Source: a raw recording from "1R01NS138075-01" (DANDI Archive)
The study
The depositors imaged calcium in anterior cingulate cortex neurons of mice, and recorded behaviour, over five days of mirror exposure, to ask which circuit mechanisms underlie mirror-induced self-directed behaviour.

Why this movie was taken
It is one of many recordings across mice and sessions, collected to relate neuronal activity to behaviour. This is mouse03, a freely moving adult C57BL/6J, deposited session 4, 9 min into a 46 min recording. The excerpt was not chosen for its content and may be uneventful. A head-mounted one-photon miniature microscope (Inscopix nVista) images GCaMP6f, brighter when calcium rises (a "two-photon" keyword in the file is overruled by the caption). Left: fluorescence at fixed contrast. Right: same field after light smoothing, with diffuse background and each pixel's median in this clip subtracted; bright is above, dark below that baseline, so steady signal is removed. Clip 0 to 59.45 s, 171 frames about 0.35 s apart, each averaging 7 raw frames (about 20 Hz), so faster changes are blurred. No motion or bleaching correction: brain movement can mimic signal. Scale not recorded; orientation may be rotated or mirrored. Behaviour is not shown, and mirror-facing times are not marked.

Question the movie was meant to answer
Where and when does calcium signal change in the imaged field during this minute, and do different spots change together or separately?

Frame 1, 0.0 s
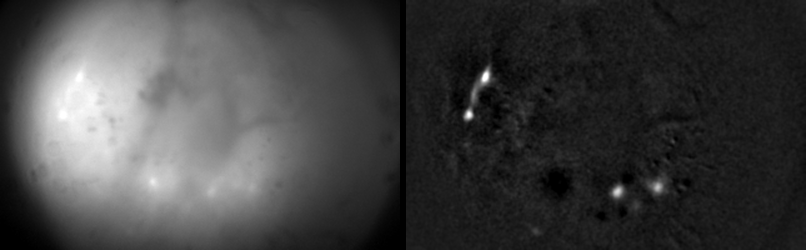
Excitatory and inhibitory neurons of the anterior cingulate cortex integrate sensory, internal and action-related inputs. When one fires, calcium enters through voltage-gated channels and binds GCaMP6f, which brightens within a fraction of a second and fades over roughly a second after a short burst. Which cell types express it here is not stated. One-photon light also collects out-of-focus neuropil, hence the broad glow, crossed by darker bands that are probably blood vessels. The study asks how such activity relates to mirror-induced behaviour; this minute can show only which sites change, and whether together.

A few sites are already above their own baselines while most of the field is quiet. At the brighter flank of the field, two compact spots are elevated along with a thin curved strand joining them. This could be one neuron's soma and a calcium-filled dendrite, or two cells with a process between them; shared timing would favour a single cell. Two rounder spots, probably somata, are also raised in the lower field. Nearby, another spot glows in the raw fluorescence yet sits below its clip median, so its calcium is probably higher for much of the minute. Small paired light-dark marks near a vessel suggest slight brain movement rather than activity.

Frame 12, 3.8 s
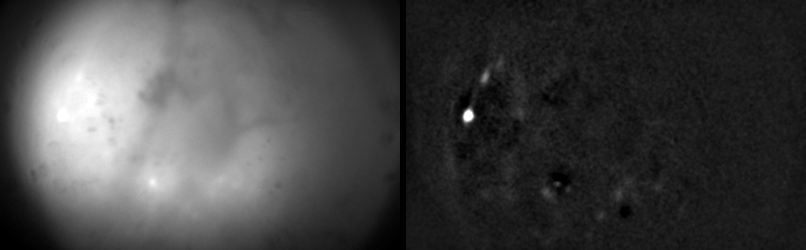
The linked pair now separates in time, arguing against a single soma firing and filling its dendrite. The lower member dims to about half by 1.0 s, then flares between 1.4 and 2.1 s and is still bright at 3.8 s, while the upper one fades throughout. GCaMP6f would be fading after one brief burst, so the lower site probably keeps firing. The strand weakens; only its end next to the lower member brightens again during the flare, so that part may belong to the lower cell and pass near a second neuron. One neuron with independently active compartments remains possible.

Elsewhere, the two lower-field somata decay without renewed activity, while another cell near them that began below its median rises modestly from about 1.7 s. At the cell thought to be below its usual level, two tiny points appear at about 2.1 s: one inside it, gone by 3.5 s, and one just beyond its edge, peaking near 2.8 s. They differ in timing, so they could be separate cells or compartments. A diffuse patch inward of the linked pair peaks near 1.0 s and is largely gone by 2.4 s, probably an out-of-focus cell or neuropil. So far activity is staggered, not field-wide.

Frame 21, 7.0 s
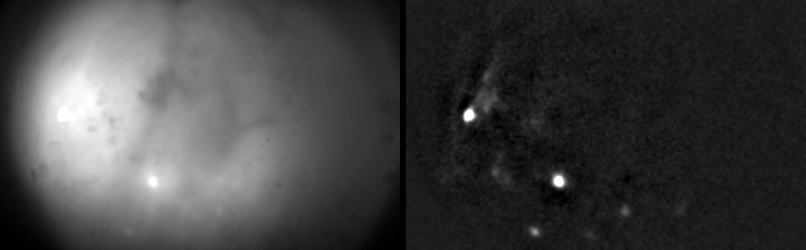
Several neurons become active within about two seconds, although not in lockstep. The lower-field cell that sat below its median recovers between 4.5 and 4.9 s, then climbs to a strong round signal that reaches the display's upper limit by about 6 s and is visible in the raw fluorescence at 7.0 s. A rise lasting more than a second suggests calcium accumulating over repeated spikes rather than one brief burst. One of the two earlier points lies inside this soma; the other, just outside, stays dark as the soma fills, so it is probably a separate cell or process. A soma near the lower margin joins between 4.9 and 5.6 s, peaks near 6 s and is already declining by 7.0 s. Another site rises from below its median, peaks near 6.6 s and weakens.

The linked pair's lower member stays bright, but its glow shrinks until about 5.2 s and expands again by 6.3 s, implying renewed firing, while its upper partner keeps fading. This strengthens the case for two cells. At 7.0 s a different diffuse patch, close beside the pair, glows while the earlier one stays dark; it is probably another out-of-focus cell or neuropil. Overlapping timing could reflect shared input or chance. Slight brain movement persists, but is far too small to explain these compact, sustained rises.

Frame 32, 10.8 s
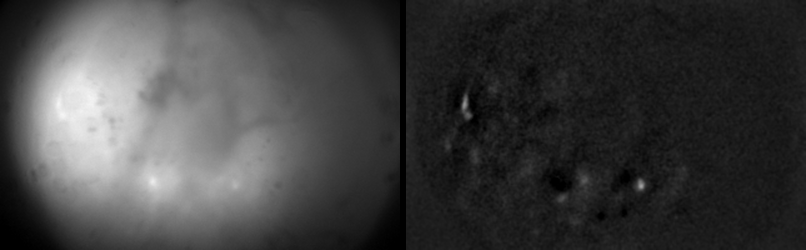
The cells active at 7.0 s run down while others fire, so activity passes between sites without synchrony. The lower-field soma dims from about 7.7 s and drops below its median by 10.5 s; its firing has probably slowed or stopped, letting calcium be cleared and GCaMP6f release it. The small spot just outside its edge glows again at 7.3–7.7 s, and a larger neighbour on the side facing the lower margin emerges at 7.7 s, peaks near 8.4 s and then fades. Their different timing argues for separate cells, although parts of one neuron remain possible. Farther along the lower field, another probable soma lights up between 9.4 and 10.1 s and is already weaker at 10.8 s, consistent with a short burst.

The linked pair's lower member fades throughout, yet a spot just outward of it, off the strand's original course, brightens from 9.4 s and outshines it at 10.1 s, with a thin line running on from it. This is probably another neuron and its process, so it does not settle which cell the original strand belongs to. Brain movement is visible around 9.1 s but amounts to a fraction of a soma's width, too little to create this spot.

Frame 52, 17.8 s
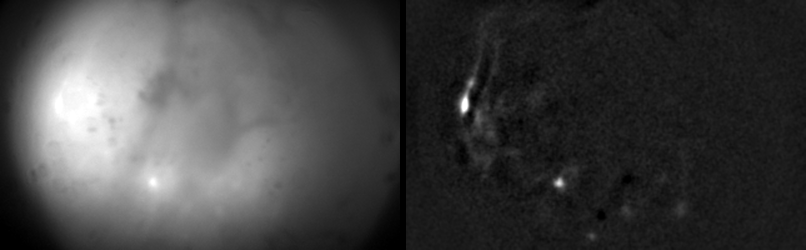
Activity keeps passing between neurons, and at the end the large lower-field soma switches back on. It stays below its median through 17.1 s, then is bright by 17.8 s in raw fluorescence too, a rise about as quick as its earlier one near 5 s. Another cell bordering it, on the side facing the flank, brightens from about 11.5 s, peaks near 12.6 s and fades by 15.4 s while this soma is low. It lies apart from the neighbour that lit at 8.4 s, so at least two separate cells border the large soma.

Between this soma and the bright flank, two probable neurons rise together at 14.3 s, peak within about 0.4 s of each other near 15.0 s and are faint by 16.8 s, fitting brief bursts and perhaps shared input.

The outer flank spot weakens, returns at 14.3 s, dips, then becomes very bright by 16.4–17.8 s, probably from renewed calcium entry; both members of the opening pair are by now near or below baseline. Paired light-dark texture marks brain movement at 11.9–15.4 s, but it is too small to produce swings of this size. A thin line extends from the spot at 17.8 s with a second one parallel to it. Edges shifted by so slight a movement would be much fainter, so calcium-filled processes, probably dendrites, are the better reading.

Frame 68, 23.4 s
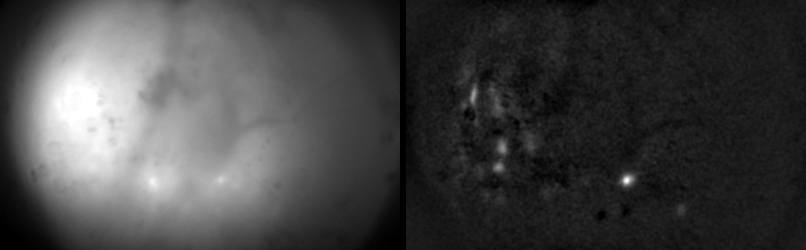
Activity in the lower field is handed from one neuron to another rather than shared. The large soma intensifies after 17.8 s, stays near the display's upper limit for about three seconds, to 21.3 s, then falls to near baseline by 22.4 s. That outlasts a single brief burst, so firing probably continued before calcium was cleared. As it fades, two of its bordering sites flare, one at 21.0 s and the other at 22.0 s, partly overlapping with it. Farther along, a soma that had been below its median rises weakly at 20.6 s and climbs to a strong signal by 23.1–23.4 s, also visible in raw fluorescence. Another nearby is raised from 19.2 to 21.0 s and drops below its median by 23.4 s. The sequence could reflect successive inputs or coincidence; it does not demonstrate a connection.

In the flank, the outer spot stays bright until about 21.7 s. A second spot, just inward, rises to a peak near 19.2 s with its own thin line running the same way as the outer spot's. Two spots each continued by a line fit two neurons with roughly parallel dendrites. Several softer sites rise weakly at 20.6 s, and two compact spots emerge from 22.7 s and are clear at 23.4 s.

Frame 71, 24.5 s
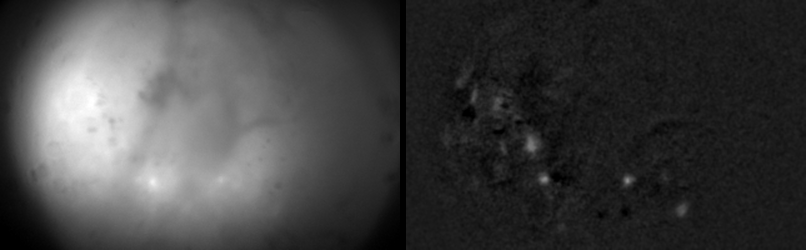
Activity shifts again, with one set of neurons clearing calcium while others load it. In the bright flank, the two compact spots seen at 23.4 s fade in parallel and are faint by 24.1–24.5 s. That speed fits GCaMP6f after a brief burst, and the shared timing suggests common input or two parts of one cell. A broader neighbouring site rises as they fall, peaks near 24.1 s and dims slightly; its soft outline suggests a soma somewhat out of focus.

In the lower field, the strong soma steadily declines, so its firing has probably slowed. A cell farther along, weakly raised for several seconds, brightens again at 24.1–24.5 s.

At 24.5 s, a compact spot switches on beside the large soma, which is itself below its median. It lies nearer the flank than the neighbour of 8.4 s and apart from the one of 12.6 s, so it is probably another bordering cell rather than either of them again. The brain shifts here by only a small fraction of the distance between these places, so displacement cannot account for it.

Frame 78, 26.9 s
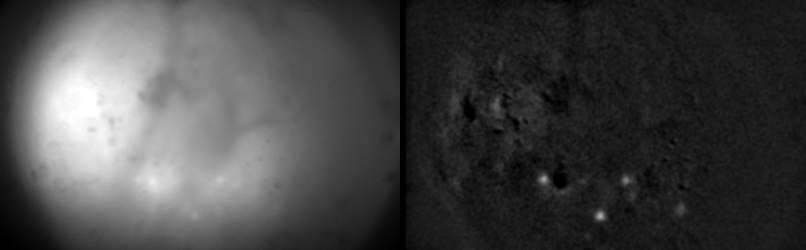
The cluster around the large lower-field soma separates further, with bordering cells active while that soma stays below its median. The one on its flank side keeps rising from 24.5 s, peaks at 25.2 s and remains partly elevated at 26.9 s. It forms its own glow in the raw fluorescence beside the still-visible large soma, as expected of a separate cell. On the soma's opposite side, a smaller spot appears by 25.5 s and fades by 26.9 s, at the same place as the outer tiny point of 2–3 s; its return favours a distinct cell or process.

Farther along, a compact soma emerges faintly at 25.2 s, is strong by 26.2 s and has dimmed by about a quarter by 26.9 s. Calcium sustained this long suggests several spikes.

The broad site beside the bright flank fades to near baseline. Two other lower-field somata also fade, then both return at 26.9 s. This could be shared input or chance. Brain movement is visible at 25.9 and 26.9 s, but it is too small to brighten whole somata by this much.

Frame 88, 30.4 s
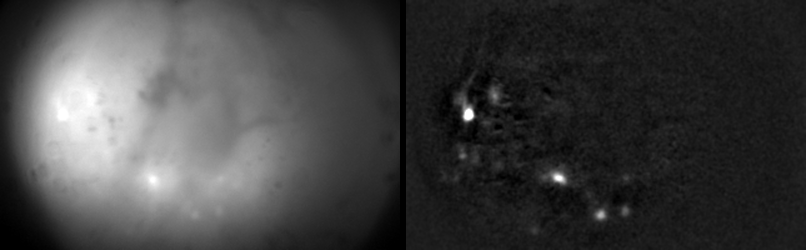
The flank soma that formed the lower member of the opening pair switches on again, and the large lower-field soma follows within about half a second. The flank soma, below its median until about 28.5 s, is clear by 29.0–29.4 s, while the large soma crosses its baseline around 29.4 s; both are intense at 30.4 s and visible in raw fluorescence. This is their first near-joint onset. Near 5 s the flank soma was already lit when the large soma began, and the flank site that lit near 17 s was the separate outer spot, so shared input is possible here but the pairing is not fixed.

The large soma's glow is elongated and lies toward the side away from the lower margin, whereas at 17.8 s it began on the opposite side. The offset exceeds the brain's movement, so this spot may hold two overlapping cells. A thin line runs from beside the flank soma at its peak, probably a dendrite.

Other cells hand over as before. One between flank and large soma, active also at 23 s, flares at 27.6 s and fades by 29.4 s, fitting a short burst. Farther along, one soma peaks around 27.6–28.0 s, then declines, while a lower neighbour climbs from below baseline to a peak near 30 s. The cell that was strong at 26.9 s empties, then reactivates at 30.4 s.

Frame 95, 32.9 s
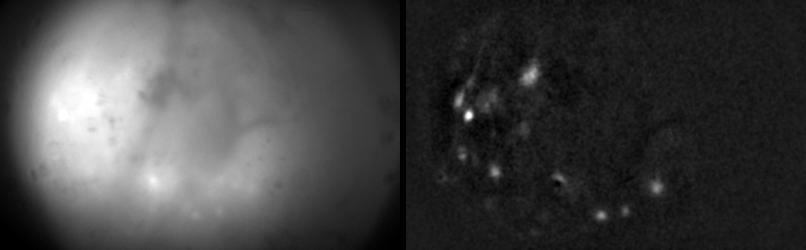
The flank soma and the large lower-field soma, which switched on nearly together, now also run down over the same period. Both stay intense until 31.5 s, so firing probably continued. The large soma then empties over about 1.5 s, and unevenly: its side facing the lower margin is already below its median at 32.5–32.9 s while the opposite rim is still lit. One cell should fade as a whole and the brain is nearly still at 32.9 s, so two overlapping cells probably share this spot. The flank soma's glow shrinks more slowly and remains bright. This one shared episode fits common input without proving it.

As they decline, other sites load calcium. A broad patch, perhaps an out-of-focus cell, emerges at 31.1 s and is strong by 32.2 s. A soma between the flank and large soma and another far along the lower field, both faint at 31.5 s, are clear by 32.2 s and still lit at 32.9 s. A small spot near the flank soma comes and goes within about 1.5 s, fitting a brief burst.

A narrow site outward of the flank soma brightens at 32.9 s while that soma fades, so it is probably another cell or its process.

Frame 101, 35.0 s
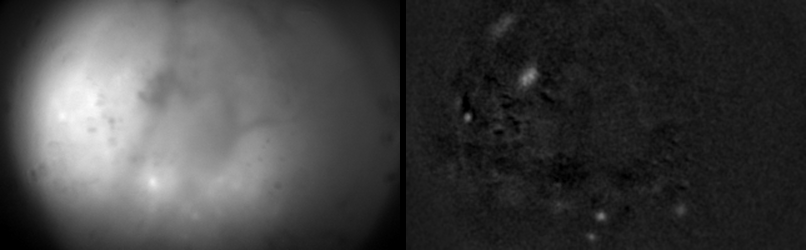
Activity thins out as most of the neurons active at 32.9 s clear their calcium with little replacing them. The flank soma, the narrow site outward of it, the diffuse patch beside them and the soma between flank and large soma all fade progressively. Their decline begins before brain movement picks up at 34.3 s, so it is probably real: firing slowed, and the calcium already inside was pumped out. The broad patch is the exception, dimming only by about a third from its peak and holding steady from 33.6 to 35.0 s, which suggests continued firing or summed light from several out-of-focus cells.

The lower field still hands over locally. Its strongest soma fades after about 33.6 s, while a small neighbour below it and a cell farther along emerge at 33.9 s, peak around 34.3–34.6 s and weaken by 35.0 s, fitting brief bursts. An elongated glow at the upper edge of the bright flank strengthens at 34.3–34.6 s and weakens again, too faint to identify. Broad darkening around the large soma at 35.0 s could be quieter neuropil or the display's background subtraction.

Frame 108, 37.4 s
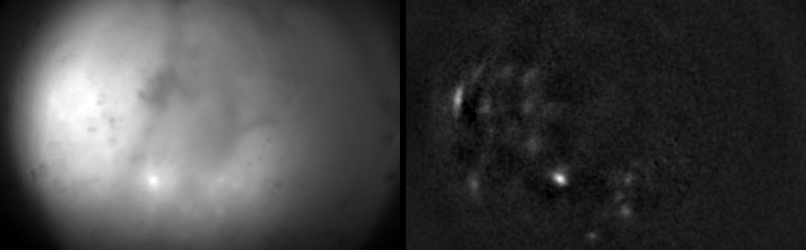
The large lower-field soma refills with calcium after its quiet spell. It is still below its median at 36.4 s, begins to recover at 36.7 s and is intense by 37.4 s, so it is probably firing densely again. As at 29–30 s, its glow starts on the side away from the lower margin, as if one of two overlapping cells leads. The narrow site outward of the flank soma brightens over the same second, clear by 36.7 s and stronger through 37.4 s, while the brain is nearly still. The flank soma itself empties to well below its median, so this is not a repeat of the joint onset near 29.5 s; any input shared with the large soma reaches different flank cells each time.

Farther along the lower field, two adjacent spots rise together, peak near 36.4 s and fade together, fitting paired cells or two parts of one neuron. Another soma just below them brightens by 37.4 s as they fade.

The broad patch finally fades, while a diffuse neighbour glows briefly at 36.7–37.1 s, probably another out-of-focus cell. A soft spot low in the flank emerges at 36.4 s and persists.

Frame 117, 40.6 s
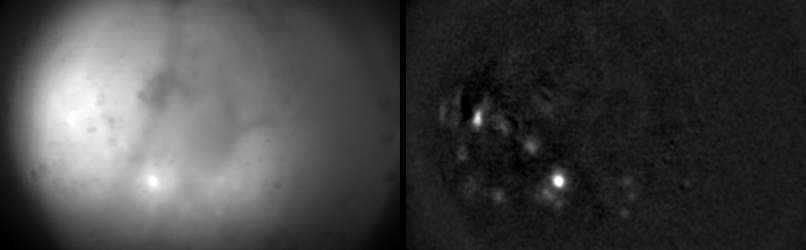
The large lower-field soma holds high calcium for more than three seconds, its longest spell near the display limit so far, and is still very bright at 40.6 s. GCaMP6f would fade after one burst, so the site has probably kept firing; the glow starts on one side and its lower-margin side joins by about 39 s, which also fits two overlapping cells. Two other neurons overlap with it only partly. The soma between it and the flank builds from 37.4 s to a peak near 38.8 s, and a compact cell farther along is strong over the same period. Both decline while the large soma stays high, so shared input may recruit them, but each has its own firing duration. A diffuse patch follows a similar course, probably out-of-focus cells.

In the flank, several parallel lines light up at 38.5–39.2 s, running the same way from small bright spots, then fade. The brain is almost still then, so shifted vessel edges cannot explain them. They are probably calcium-filled dendrites of several neurons, aligned as the apical dendrites of neighbouring pyramidal cells are. At 40.6 s the inner flank spot first seen near 19 s brightens sharply and is faintly visible in the raw fluorescence, so it is probably a soma. Weak spots also appear beside the large soma.

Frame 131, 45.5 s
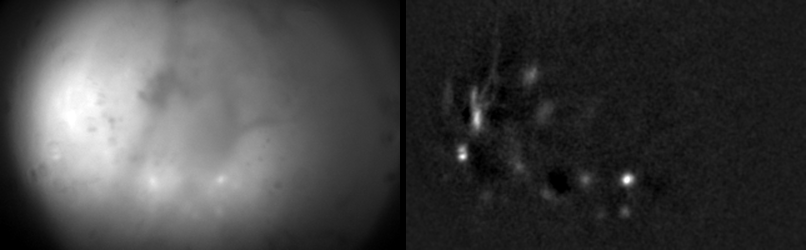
The large lower-field soma ends its long active spell: it dims after 41.3 s, is near baseline by 43.7 s and sits well below its median by 44.8 s. Firing has probably slowed or stopped, letting calcium be cleared. The bordering cell last seen at 12.6 s strengthens as it empties, peaks around 42.7–43.0 s and then fades, again supporting two separately active cells.

Farther along, two nearby somata alternate. The lower one is strong at 42.3–43.0 s, nearly gone by 44.8 s and beginning to return at 45.5 s. The upper one, modest at 41.3 s and faint again at 42.3 s, becomes intense by 44.8 s and stays so, also in raw fluorescence, so nearby cells need not share timing.

In the flank, the inner spot weakens and returns strongly at 45.5 s, and the outer spot lights briefly near 42.7 s. The dark patch between them is the flank soma, below its median throughout, so bright lines on either side of it belong to different cells rather than to one shifting edge. A two-lobed site rises and dips as one, fitting one cell or paired cells; its dips at 41.6 and 43.4 s come when the brain is nearly still, so they are probably real lulls in firing. Two diffuse sites glow at 45.5 s, probably out-of-focus cells.

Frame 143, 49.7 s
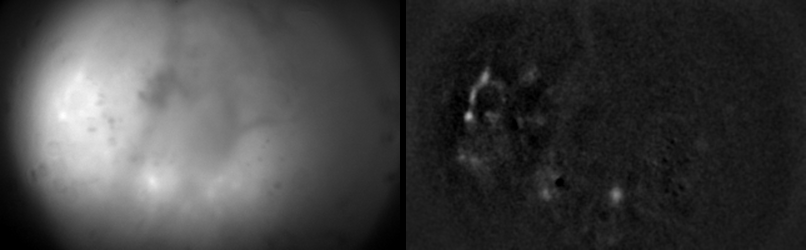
Calcium keeps moving between neighbouring neurons while the large lower-field soma stays below its median, so that site is probably firing little. Farther along, the intense upper soma fades from 45.5 s as its lower neighbour is strong from 45.8 to 46.9 s, then weakens: another local handover. By 49.7 s both are near baseline, and a third soma between them, one of those lit at the start of the minute, has switched on. The bordering cell that lit at 12.6 and 43 s returns by 48.3 s, peaks near 48.6 s and then fades.

In the flank, the inner spot fades and the flank soma takes over, intense at 47.2–48.6 s. The strand's swollen part beside it was already bright at 45.8 s, before this soma crossed its baseline, and peaks near 47.9 s. Both then weaken together, and by 49.7 s the strand's upper member has relit, redrawing the curved pair of the opening. Joint fading fits one soma and its dendrite, but the strand's earlier start favours a second cell or a locally active dendrite. The two-lobed site fades as one. The two diffuse sites peak about 1.5 s apart, suggesting separate out-of-focus sources.

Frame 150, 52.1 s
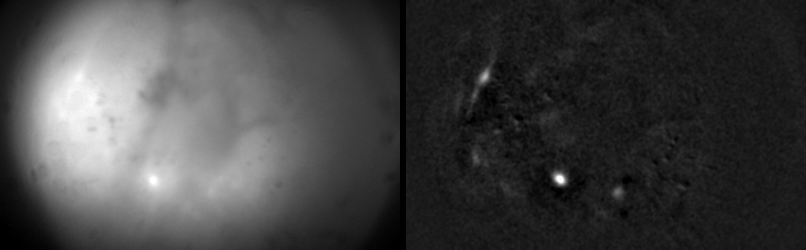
The large lower-field soma fires again after its quiet spell. It is below its median at 49.7 s, recovers through 50.0–50.4 s, and is intense from 50.7 s onward, in raw fluorescence too, so it has probably fired a dense burst and then kept firing. Its first glow is again elongated and lies toward the side away from the lower margin, as at 29.7 and 37.1 s. The brain is nearly still, so this recurring offset supports two overlapping cells, with the same one leading.

Two other sites rise with it but run down sooner. The third soma farther along and a soft double site low in the flank, distinct from the earlier two-lobed one, both peak near 50.4 s, then fade while the large soma stays high. Both fit short bursts; their shared onset could reflect common input or chance.

The flank soma is nearly gone by 51.4 s, whereas the strand's upper member persists and strengthens at 52.1 s, with thin lines extending from both its ends. This weakens a single-cell reading of the pair, since the two again separate in time. Because the large soma switches on as the flank soma fades, the two neighbourhoods are not reliably coupled.

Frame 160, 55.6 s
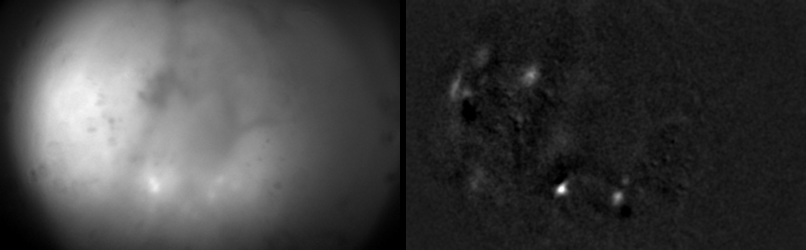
The large lower-field soma ends its burst, and a bordering cell lights after it. The soma dims from 52.8 s and is near baseline by 54.6 s, its firing having probably slowed while calcium is cleared. Small spots on its lower-margin side glow briefly at 53.2–53.5 s; one of them then emerges strongly from 54.9 s and is intense by 55.6 s, in raw fluorescence too, beside the now-dark soma. This place matches neither of the cells that lit on the flank side near 12.6 and 25 s, nor quite the neighbour of 8.4 s, so several cells border the large soma. Brain movement is far too small to confuse them.

Farther along, a cell near the lower margin flares at 52.5–53.2 s and fades over the next two seconds, fitting a short burst. The third soma, faint by 53.2 s, reactivates at 53.9 s, stays high around 54.2–55.3 s and declines, while the cell bordering it stays below its median.

In the flank, the strand's upper member fades steadily after 52.5 s. The broad inward patch that was lit at 31–36 s rises again from 54.9 s, probably an out-of-focus neuron. A thin outer line comes and goes faintly beside the dark flank soma; it is weak here, so whether it is a process or a displaced edge stays open.

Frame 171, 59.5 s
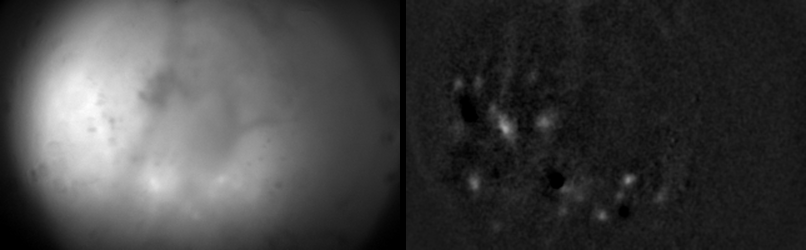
The cell bordering the large lower-field soma now runs down, and after a lull around 57–58 s activity resumes mainly in the flank. The bordering cell peaks at 56.0 s and a smaller spot touching it at 56.7 s; both are only weakly raised by 59.5 s, fitting bursts followed by calcium clearance. The large soma stays below its median, so the cells remain separable.

Between 57.4 and 58.8 s an elongated inner-flank site, a rounder one beside it and a soft one lower in the flank rise together and stay raised at 59.5 s, perhaps through shared input. All three outlast the slight movement at their onset, favouring calcium. The thin line from the elongated site runs the same way as the lines from other flank spots, so it is probably a dendrite. The broad inward patch fades.

Farther along, the third soma dims and a neighbour just above it takes over from 58.1 s; another near the lower margin emerges by 58.8 s.

Over this minute, then, spots mostly changed separately, with partial overlaps but no field-wide event; without behaviour shown, none can be tied to mirror-facing.

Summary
Anterior cingulate neurons combine sensory, internal and action-related inputs. When they fire, calcium enters and brightens GCaMP6f, then is cleared over about a second or more, so long bright spells imply repeated spiking. Over this minute, activity passed among about thirty sites, most of them in the bright flank and the lower field.

The large lower-field soma was the clearest site. It was strongly lit in five episodes, about 5–9, 18–22, 30–32, 37–42 and 50–53 s, with quiet spells between. Its brightest part shifted between and within episodes by more than the brain moved, so it is probably two overlapping cells. At least four separate places border it, and they lit at different times (8.4; 12.6, 42.7 and 48.6; 25.2; 56.0 s). Farther along, nearby somata alternated (43–47 s).

In the flank, a compact soma, an outer spot, an inner spot, a strand with its upper member, and diffuse, probably out-of-focus cells each flared on their own schedule. Thin parallel lines running from several of these spots are probably dendrites. Activity thinned near 35 and 57 s, then resumed mainly in the flank by 59.5 s.

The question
The movie answers this partly. It shows well where and roughly when calcium changed: in compact sites in the flank and lower field, with little elsewhere. Dim or deep cells could be missed, and a dark site need not be silent: in visual cortex, typical population imaging detected only a minority of one- or two-spike events (PMC8060029). Spots mostly changed separately. At most eight of 28 followed sites were bright together, no more than independent timing would give, and no field-wide event appeared. The flank soma and large soma switched on together near 29.5 s, but not at 17.8, 37 or 50.7 s. Brain movement stayed well below a soma's width and is too small to make the main spots or lines, although very faint texture remains uncertain. The display limit hides the peaks of the brightest cells, and 0.35 s averaging hides finer timing. Any link to mirror-facing cannot be tested here.

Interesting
1. The cells bordering the large soma were often lit when it was dark. This could mean local inhibition, different inputs or chance. I am fairly sure they are several separate cells, but their overlap with the soma was not clearly less than chance, and the display's background subtraction slightly darkens the surroundings of a bright soma. Source extraction over the whole session, compared with time-shifted traces, would test opposition; silencing local interneurons would test inhibition.

2. The large soma alternated lit episodes of roughly three to six seconds with quiet spells of five to nine. This could reflect an internal rhythm, sustained input, a recurring behaviour, or two overlapping cells recruited together. I am confident in the episodes, but five cannot establish a rhythm. Unmixing the two sources, interval statistics over 46 minutes and aligned behaviour video would help.

3. The strand sometimes brightened with the flank soma (47–49 s) and sometimes without it (45.8 s), and its upper member lit alone at 52 s. It could be a locally active dendrite or another cell's soma and process. In visual cortex layer 5 neurons, soma, trunk and tuft signals are highly coupled (PMC6974354), which favours separate cells, but my confidence is low. Two-photon imaging with sparse labelling, tracing the strand to its soma, would decide.

